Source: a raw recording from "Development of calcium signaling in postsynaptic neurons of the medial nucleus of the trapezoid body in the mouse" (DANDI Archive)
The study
The MNTB is an auditory brainstem relay of glycinergic neurons, each driven by a giant glutamatergic synapse, the calyx of Held. The authors image calcium in MNTB neurons in slices from mice aged one day to three weeks, spanning hearing onset (about day 12), while giving receptor agonists or trains of electrical stimuli.

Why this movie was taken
It is one of many recordings made to compare receptor-driven calcium signals across ages; it was not chosen for what it shows and may be uneventful. Here NMDA, agonist of NMDA-type glutamate receptors, is applied to a slice from a female P14 mouse; time and dose are not stored. Widefield GCaMP fluorescence (brighter when calcium rises). Left: fluorescence at fixed contrast, not bleaching-corrected. Right: dF/F against each pixel's first 40 s, smoothed, roughly corrected for regional fading, background not subtracted; dark grey is no change, black -7.9%, white +23.6%. Motion is not corrected: on the right, paired light and dark edges suggest tissue movement, slowly darkening cells may be bleaching, and horizontal bands or uniform shifts may be optical. 100 frames, about 6 s apart (every second raw frame, pixels binned 4x4), 0 to 594.5 s. Scale not recorded; the view may be rotated or mirrored.

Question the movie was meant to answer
Does fluorescence in P14 MNTB neurons change during a recording with NMDA application and, if so, when, in which cells, and for how long?

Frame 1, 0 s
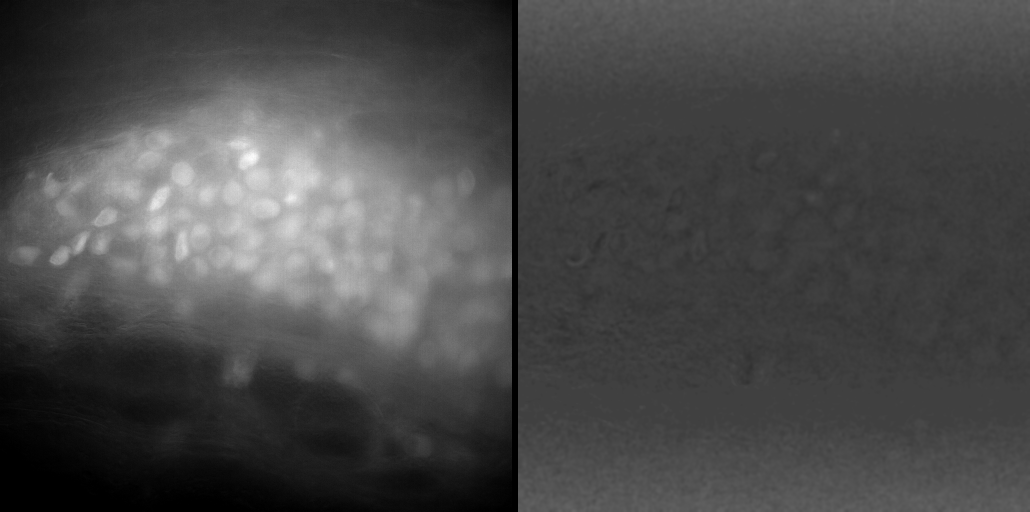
The medial nucleus of the trapezoid body lies in this slice as a dense wedge of rounded principal neurons, the glycinergic cells that turn excitation from the opposite ear into precisely timed inhibition. In the intact brainstem each is driven by one calyx of Held, whose glutamate opens fast AMPA receptors and, to an extent that changes with age, NMDA receptors. NMDA receptors admit calcium, but at rest magnesium blocks their pores (PMC5541344), so the agonist works best on cells that also depolarise. Voltage-gated channels and internal stores can add calcium, while pumps and mitochondria clear it. A developmental decrease in these receptors has been reported, but other work finds that maturing mouse and rat MNTB neurons keep NMDA receptor currents, which become faster as GluN2C comes to dominate (PMC4929335). So P14 asks how much of that calcium route remains.

The neurons now appear to be at rest: dF/F across the nucleus is close to flat, with only a couple of faintly lighter spots and thin paired edges around some somata that suggest slight tissue shift. Basal GCaMP fluorescence differs widely between cells. A few compact or elongated somata are much brighter, which could mean stronger expression, a shallower position or raised resting calcium, perhaps from slicing damage. Faint streaks in the surrounding tissue are probably fibre tracts. This frame belongs to the baseline, so it cannot itself establish a response.

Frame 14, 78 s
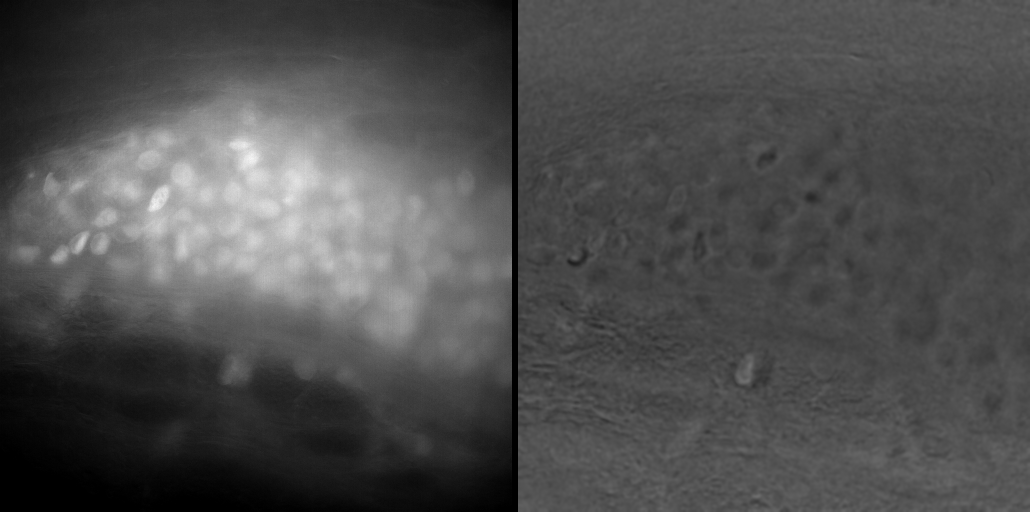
The principal neurons show no convincing calcium rise yet. Many somata across the middle of the nucleus darken gradually in dF/F from about 36-54 s, while the tissue between them stays level or lightens slightly, so the fluorescence of the nucleus as a whole stays within about half a percent of its starting value. NMDA receptor calcium entry should raise that total, so if the agonist has arrived, it has not yet produced a detectable gain.

A slow change of focal depth probably explains the darkening. Soma contrast falls by several percent in the middle and broad end without any net loss of light, as it would if somatic fluorescence were spreading into the gaps. The slice barely slides sideways, but an isolated cell beyond the nucleus develops a light edge paired with a dark one and streaks sharpen in the fibre-rich tissue, which fits the focal plane moving there too. Bleaching of GCaMP looks minor so far, since it would lower the total. A real fall in resting calcium is unlikely. Slight swelling of the slice could shift the focus, though nothing here ties it to NMDA.

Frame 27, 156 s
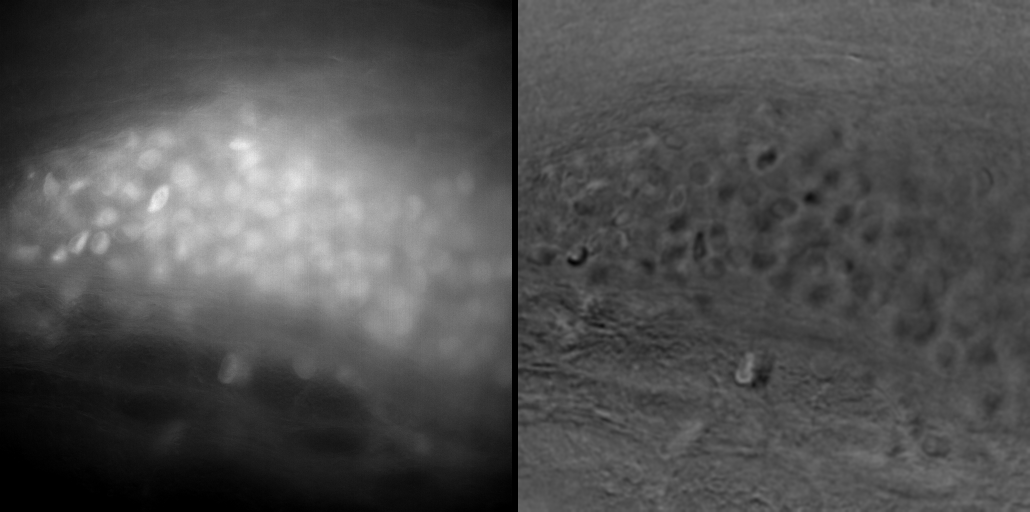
The principal neurons still show no calcium rise that NMDA receptor entry would explain. The same mid-nucleus somata that were dark at 78 s keep losing contrast, more clearly from about 120 s, and fainter neighbours toward the broad end of the nucleus join them. No soma brightens and recovers, and no wave of brightening crosses the nucleus as agonist washing in might cause.

Focal drift remains the best explanation. Many cells darken across the whole soma, yet the nucleus as a whole still emits as much light as at the start, so light is being redistributed into the gaps and not lost, which leaves little room for bleaching or a broad fall in resting calcium. The nucleus has still barely moved sideways; the paired edges on the isolated cell outside it and the sharpening fibre streaks fit a change of depth. Rims around some somata could also reflect slight cell swelling, but focus drift would look the same. The brief dimming at 102 s is confined to strips along two edges of the picture and spares the nucleus between them, so it is optical.

The agonist may not have arrived, or magnesium block and few available NMDA receptors may keep calcium entry below detection; these frames cannot separate them.

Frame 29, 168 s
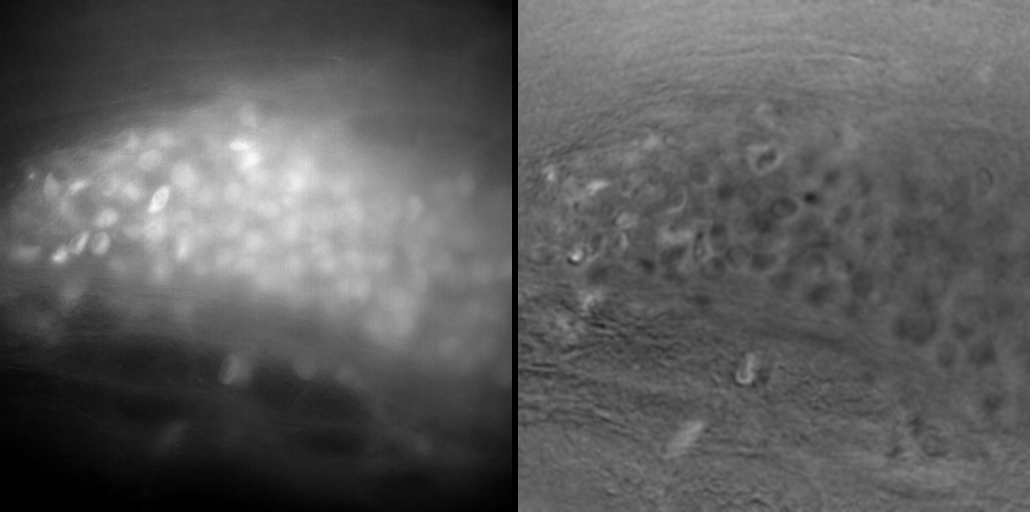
Calcium is now very probably rising in the principal neurons, the first change in this recording that fits NMDA arriving. After a flat baseline the nucleus as a whole gains about 1% by 162 s and 2% by 168 s. The narrow end leads: its somata gain about 4%, and most are already above baseline, while those of the middle and broad end gain about 2% and are only beginning to follow. Focal drift can redistribute light but cannot easily raise the total across the nucleus, and the tissue has moved far less than a soma's width, which favours calcium entry.

Many mid-nucleus and broad-end somata still look dark, but that is the contrast they lost earlier, on which a small gain is now superimposed. The early cells may meet the agonist sooner, lie shallower, or be more depolarised, which would relieve magnesium block. The signal between somata rises about as much as the somata themselves, so it could come from dendrites, glia or out-of-focus neurons. Part of the lightening far outside the nucleus is an edge-strip illumination change. An elongated, cell-like body well outside the nucleus also stands out more, which could be calcium or a change of focus. Continued growth would strengthen the calcium reading.

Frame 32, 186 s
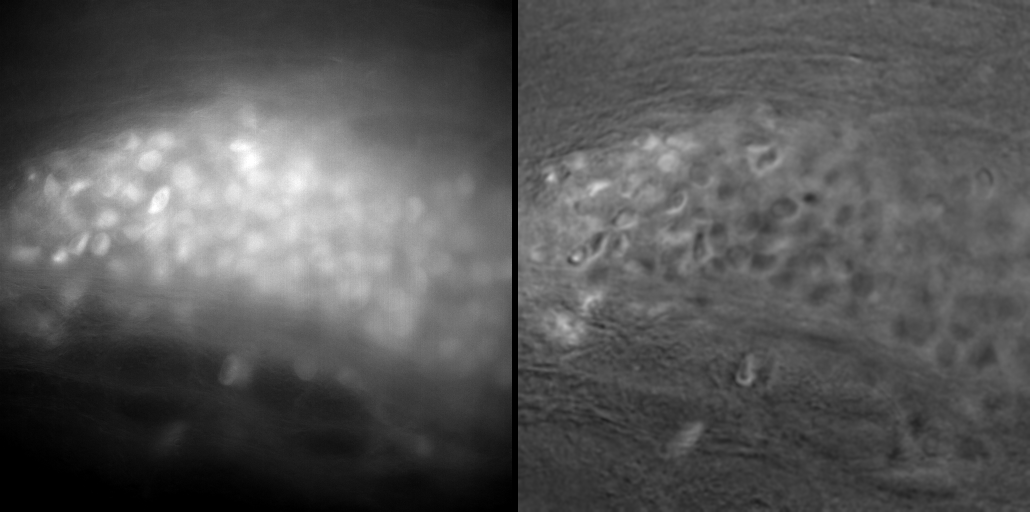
Principal neurons throughout the nucleus are now very probably taking up calcium, as the growth I hoped for has appeared. The narrow end is still ahead: a cluster of rounded somata along one border brightens step by step to about 8% above baseline, filling whole cell bodies in raw fluorescence as well as dF/F. The middle and broad end climb too, by about 4% and 3%, with nearly every soma there above its pre-rise level. A patch just outside the narrow end also brightens, perhaps other neurons or glia. A rise over tens of seconds suits agonist diffusing into the slice, with sustained NMDA receptor entry and possibly voltage-gated calcium channels opened by depolarisation.

Many mid-nucleus somata still look dark against their surroundings because they had lost contrast before the rise, so recruitment is uneven in strength and slightly staggered, but it is not confined to one region. The slice has begun to slide since about 162 s, by roughly a pixel or two, so an elongated soma at the narrow end darkens beside a sharpening light edge. The abrupt darkening at 186 s follows strips along the edges of the picture, not anatomy, and is optical.

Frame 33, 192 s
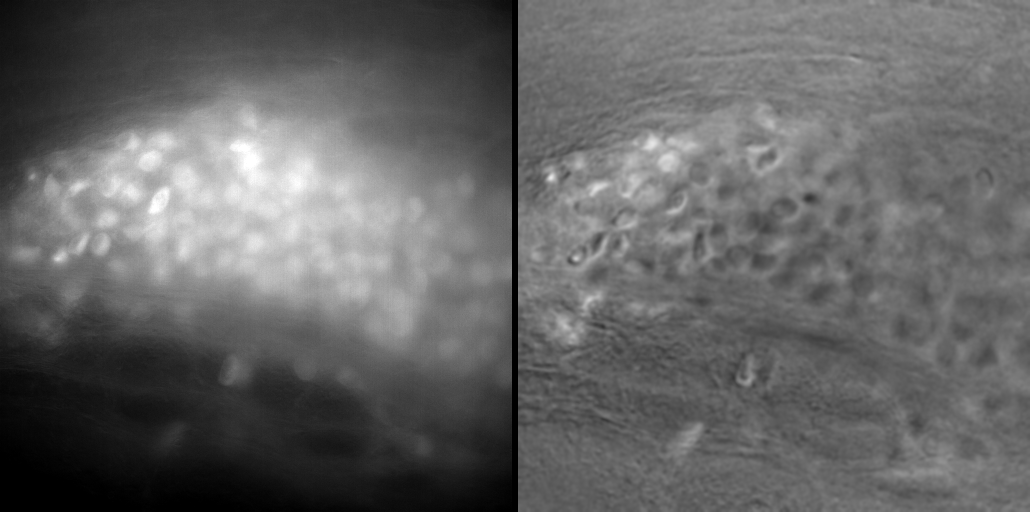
Calcium is still climbing in principal neurons across the nucleus over these six seconds. The border cluster at the narrow end gains about three more points, to roughly 11% above baseline, across whole cell bodies, and the patch just outside this end stays raised. The middle and broad end gain a further 1-1.5 points, so every region is now clearly above its baseline. Calcium entry is therefore still outpacing clearance by pumps and mitochondria, as expected while agonist is present or still accumulating in the slice.

The surroundings also lighten, largely reversing the drop at 186 s. That reversal is optical along the edge strips of the picture, but the nucleus lies mostly between those strips, where the illumination is steady, so its gain is not explained by it. Many mid-nucleus somata remain darker than the gaps beside them because their earlier loss of contrast persists. The light between somata rises as much as the somata, so out-of-focus cells and dendrites must contribute, and the size of any one neuron's response is uncertain.

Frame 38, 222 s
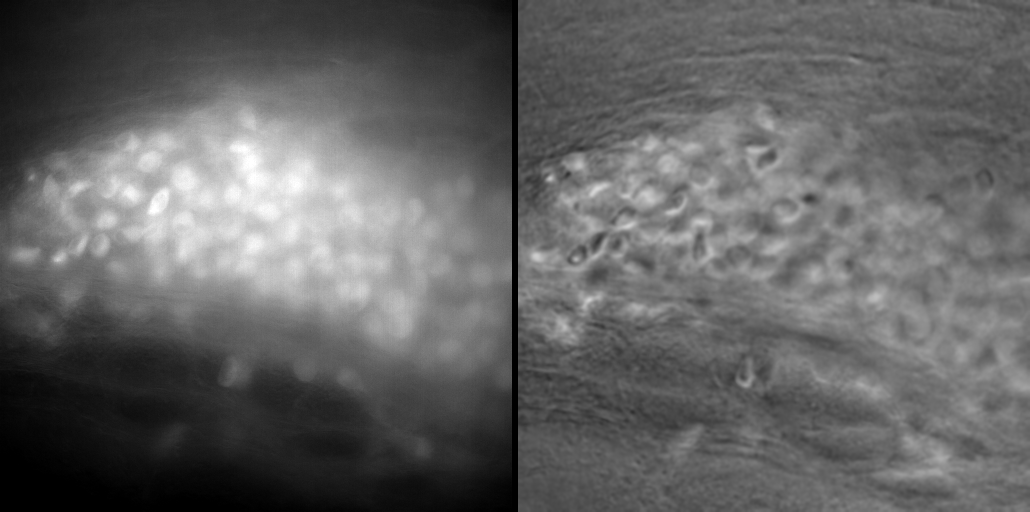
Calcium has reached a first peak: the narrow-end neurons crest at about 200-204 s and then decline, while the middle and broad end keep gaining until about 204-222 s. By 222 s the whole nucleus stands about 7-8% above baseline. The gain in the middle and broad end continues the climb that began around 168-180 s, and many of their somata stand out more clearly in raw fluorescence. A shift of focus could sharpen them, but it would not raise the light from the whole nucleus.

The order, narrow end first by roughly 10-20 s, would fit agonist spreading across the slice, although differences in depth or receptor number could also stagger the cells. The narrow-end border cluster falls from about 13% at 204 s to 8-9% at 222 s. Clearance by pumps and mitochondria may now exceed entry there as NMDA receptors inactivate or desensitise, or agonist falls, and focus drift could contribute. The mid-nucleus cells that still look dark have risen as well, once the slide of the slice is followed; their gain is hidden by earlier loss of contrast. Brightening among fibres beside the broad end could be glial, neuronal or movement.

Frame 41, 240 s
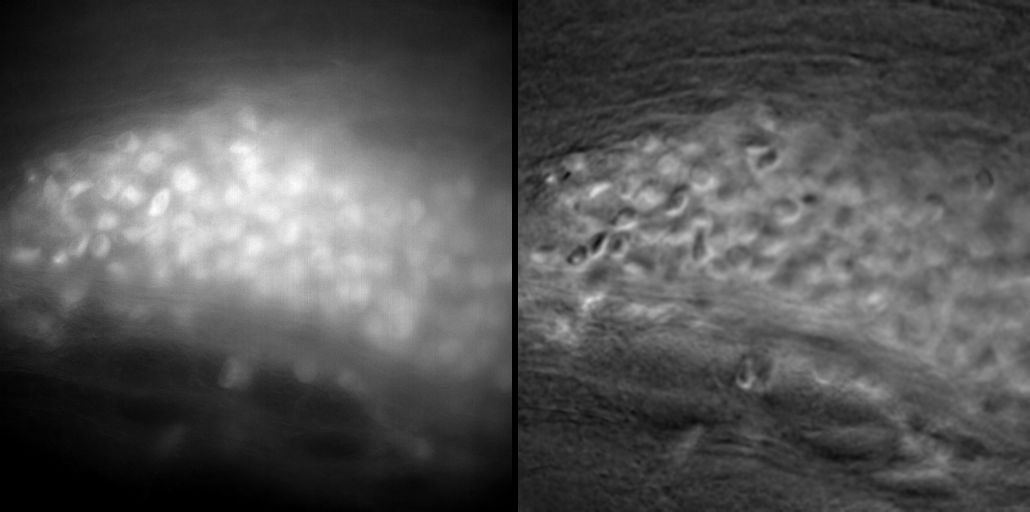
Calcium sags slightly in the principal neurons throughout the nucleus. The fall since 222 s is about one to two points everywhere: the narrow end drops from near 6.5% to 5%, the middle from 8% to 7% and the broad end from 7% to 6% above baseline. The narrow-end border cluster, at about 6-7%, has now lost close to half of its peak. Clearance would then be slightly ahead of entry, either because agonist is falling or because NMDA receptors are inactivating, and the simultaneous sag in all regions does not repeat the staggered order of the rise, so a mechanical change in the slice could contribute.

At 240 s the nucleus stands out more sharply only because the fibre-rich tissue around it darkens abruptly. That drop is optical: it runs in strips along the edges of the picture, cutting across anatomy, and leaves the middle of the field almost unchanged. One narrow-end soma stands out more in raw fluorescence, but its uneven, edge-weighted dF/F gain could be drift. Mid-nucleus somata that look dark are still above their pre-rise level.

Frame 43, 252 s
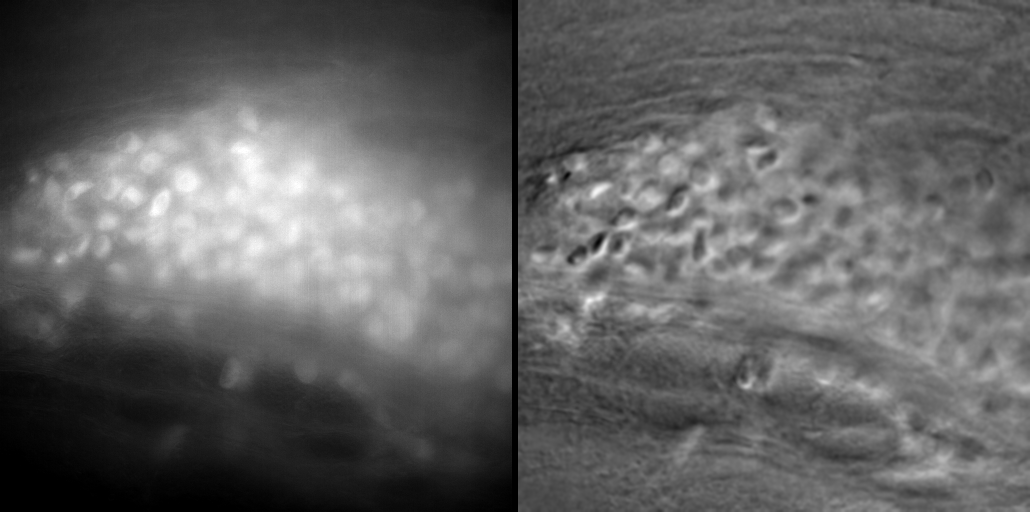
The principal neurons stop losing signal and begin to regain it. By 252 s the nucleus as a whole is back near 7.5% above baseline, almost one point up on 240 s, with the narrow end and its border cluster recovering about one to two points and the middle and broad end by about half a point. If real, this would be a second phase of calcium entry, for example from lingering agonist with renewed depolarisation or release from stores.

The slice also jerks sideways by about a pixel at the narrow end between 240 and 252 s, and the gain appears in all regions at once, so a mechanical change of depth or light path is a strong rival. I would not count it as a separate response. Somata look slightly darker against the gaps between them because the gaps brighten more than they do, which fits a slow loss of focus.

The fibre-rich tissue at the picture's edges lightens abruptly by 246 s, reversing the drop at 240 s, and that part is optical. One narrow-end soma gains a stronger bright edge, but paired edges persist around its neighbours, so drift remains as likely as calcium entry there.

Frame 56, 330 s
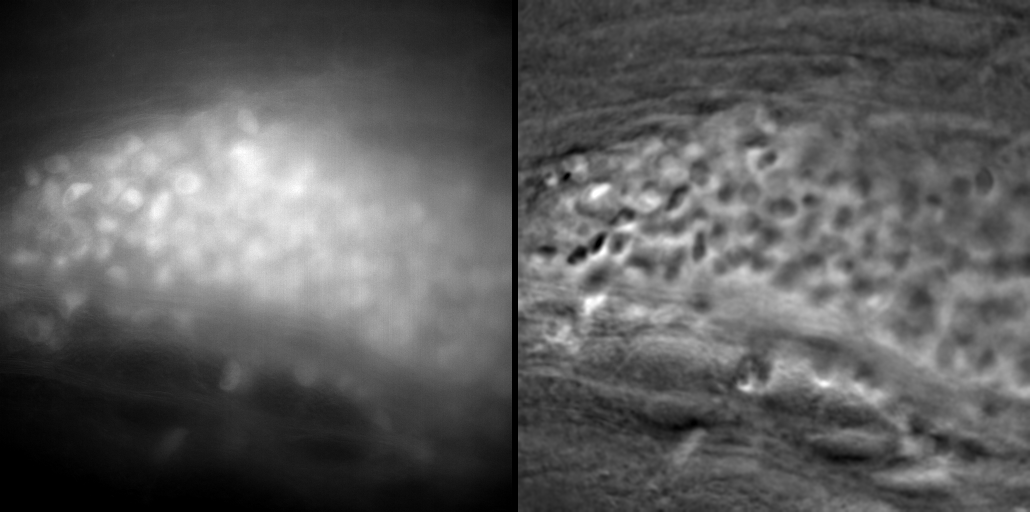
The principal neurons pass a second, broad maximum at about 264-276 s and then lose signal. The nucleus as a whole reaches about 8.5% above baseline, slightly higher than the first peak, although the narrow-end border cluster stays below its own; it then eases to just under 7% by 330 s. Clearance now exceeding entry, as agonist falls or NMDA receptors inactivate, would produce such a slow decline. The synchronous second hump is harder to assign, since it followed a sideways jerk of the slice: it could be continued calcium entry or a mechanical change.

Many mid-nucleus and broad-end somata look dark at their original positions, but the slice has slid by about five to seven pixels, a good part of a soma's width. Followed along that slide, nearly all are still above their pre-rise level, by about 4-5% on average. Their contrast keeps falling, and broad-end cells fade into the surrounding haze in raw fluorescence, so defocus exaggerates the somatic loss.

At the narrow end, paired edges mark the displaced somata. In the patch outside it, cell outlines become clearer, which suggests cells coming into focus. The surrounding tissue's drops at 306 and 330 s are optical edge strips.

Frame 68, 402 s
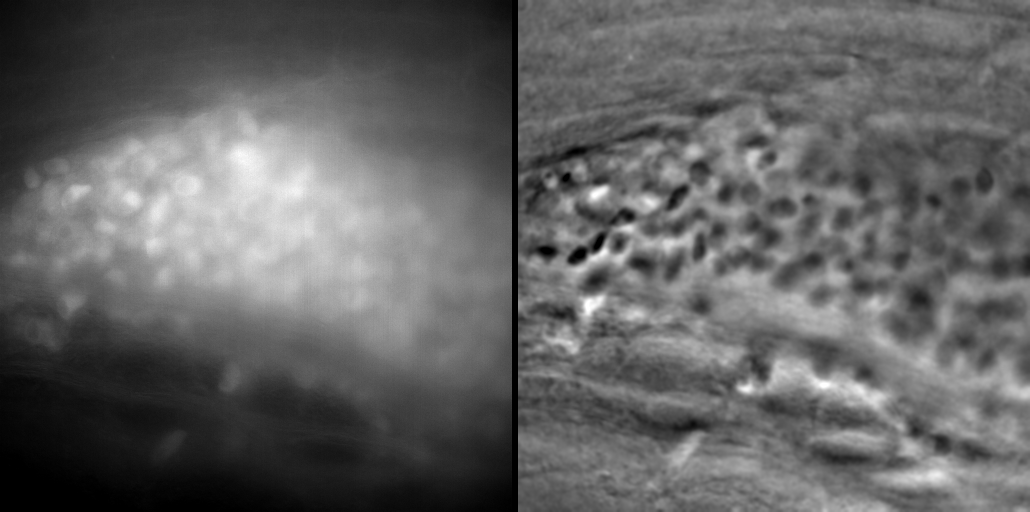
The principal neurons continue their slow decline, with no new rise. By 402 s the nucleus as a whole is still about 5% above baseline, and somata followed along the slide average only 1.5-2.5% above theirs, most of them still positive. At the narrow end the rounded cells near one border drop by a few points, and only a few bright remnants persist. That fits calcium clearance still under way more than four minutes after the rise began, with GCaMP bleaching and loss of focus also pulling the signal down.

The mid-nucleus and broad-end somata look darker and more distinct in dF/F largely because the slice keeps sliding, now by about seven to ten pixels since the rise began, so the places where somata started have been vacated. Lost focus adds to this, since the light between somata falls less than the somata do. I cannot yet read an end of the response.

The patch outside the narrow end now contains sharper cell outlines, so it more probably reflects cells brought into focus than sustained NMDA receptor entry. The surround's dip at 390 s reverses by 402 s and is optical.

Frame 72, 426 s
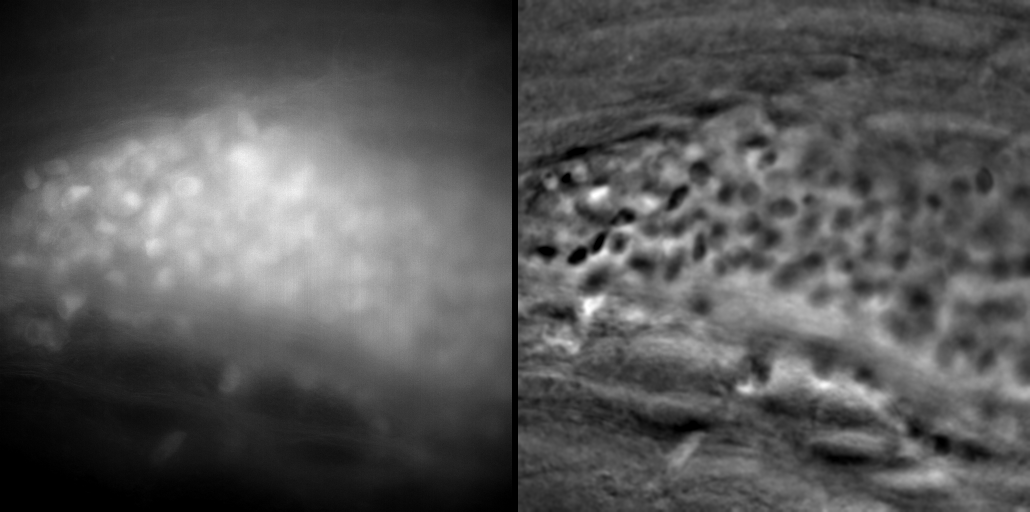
The principal neurons lose a little more signal over these 24 s: the nucleus as a whole falls from about 5% to 4% above baseline, and somata followed along the slide lose about one point in every region, bringing their average close to the starting level. No soma shows a new rise. If NMDA is still present, it is driving no new calcium entry large enough to detect. The steady fall fits calcium still being cleared, with bleaching and defocus adding to it, because the light between somata remains about 3-4% above baseline while the somata themselves fade faster.

The pattern of dark and bright spots barely changes, since the slice slides by less than a pixel, so the decline shows in the level and not in the pattern.

The one abrupt event, at 426 s, is a darkening of fibre-rich tissue on both sides of the nucleus, with little change among the somata. It follows strips along the picture's edges like the earlier reversible dips, so it is optical and not a calcium fall.

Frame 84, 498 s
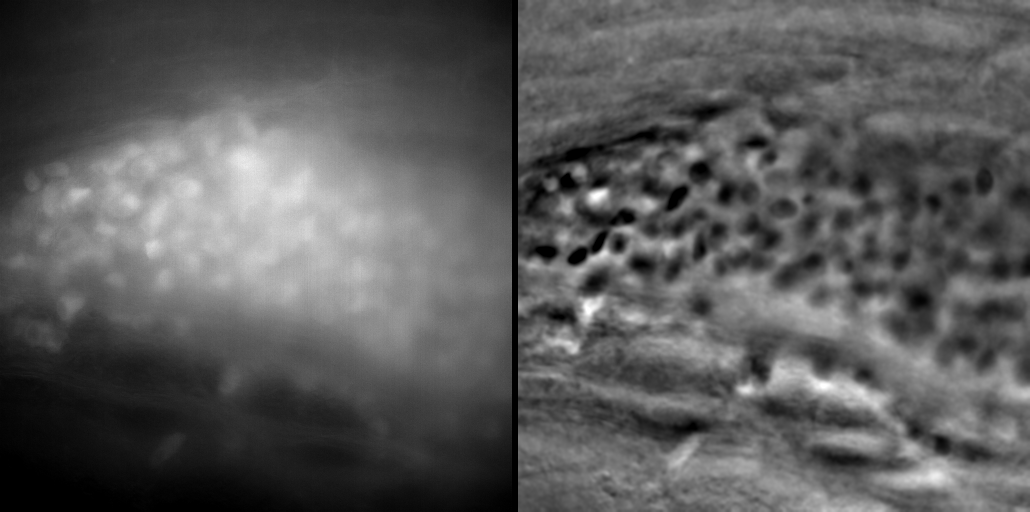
The principal neurons show no new calcium entry over these 72 s; they continue a slow loss of signal. The nucleus as a whole falls from about 4% to 2% above baseline, and most somata, followed along the slide, now drop below their starting level by about 1.5-2.5% on average. At the narrow end, the secondary bright remnants beside the brightest one fade step by step, and a rounded soma near the border, already dark, darkens further.

The shared decline fits the last calcium clearance, since the nuclear signal is still returning toward baseline. Somata falling below it points to bleaching and lost focus, because a resting calcium level lower than at the start is unlikely in so many neurons. Displacement has not settled: the slice slides a further two pixels or so, and at the narrow end a compact bright cell stays visible that could not be seen there before the rise, as expected if the focal plane has moved through the tissue. Darkness at a soma's original place is therefore not a calcium reading. The fibre-rich tissue lightens while the somata dim, reversing the dip at 426 s, which is again an optical shift.

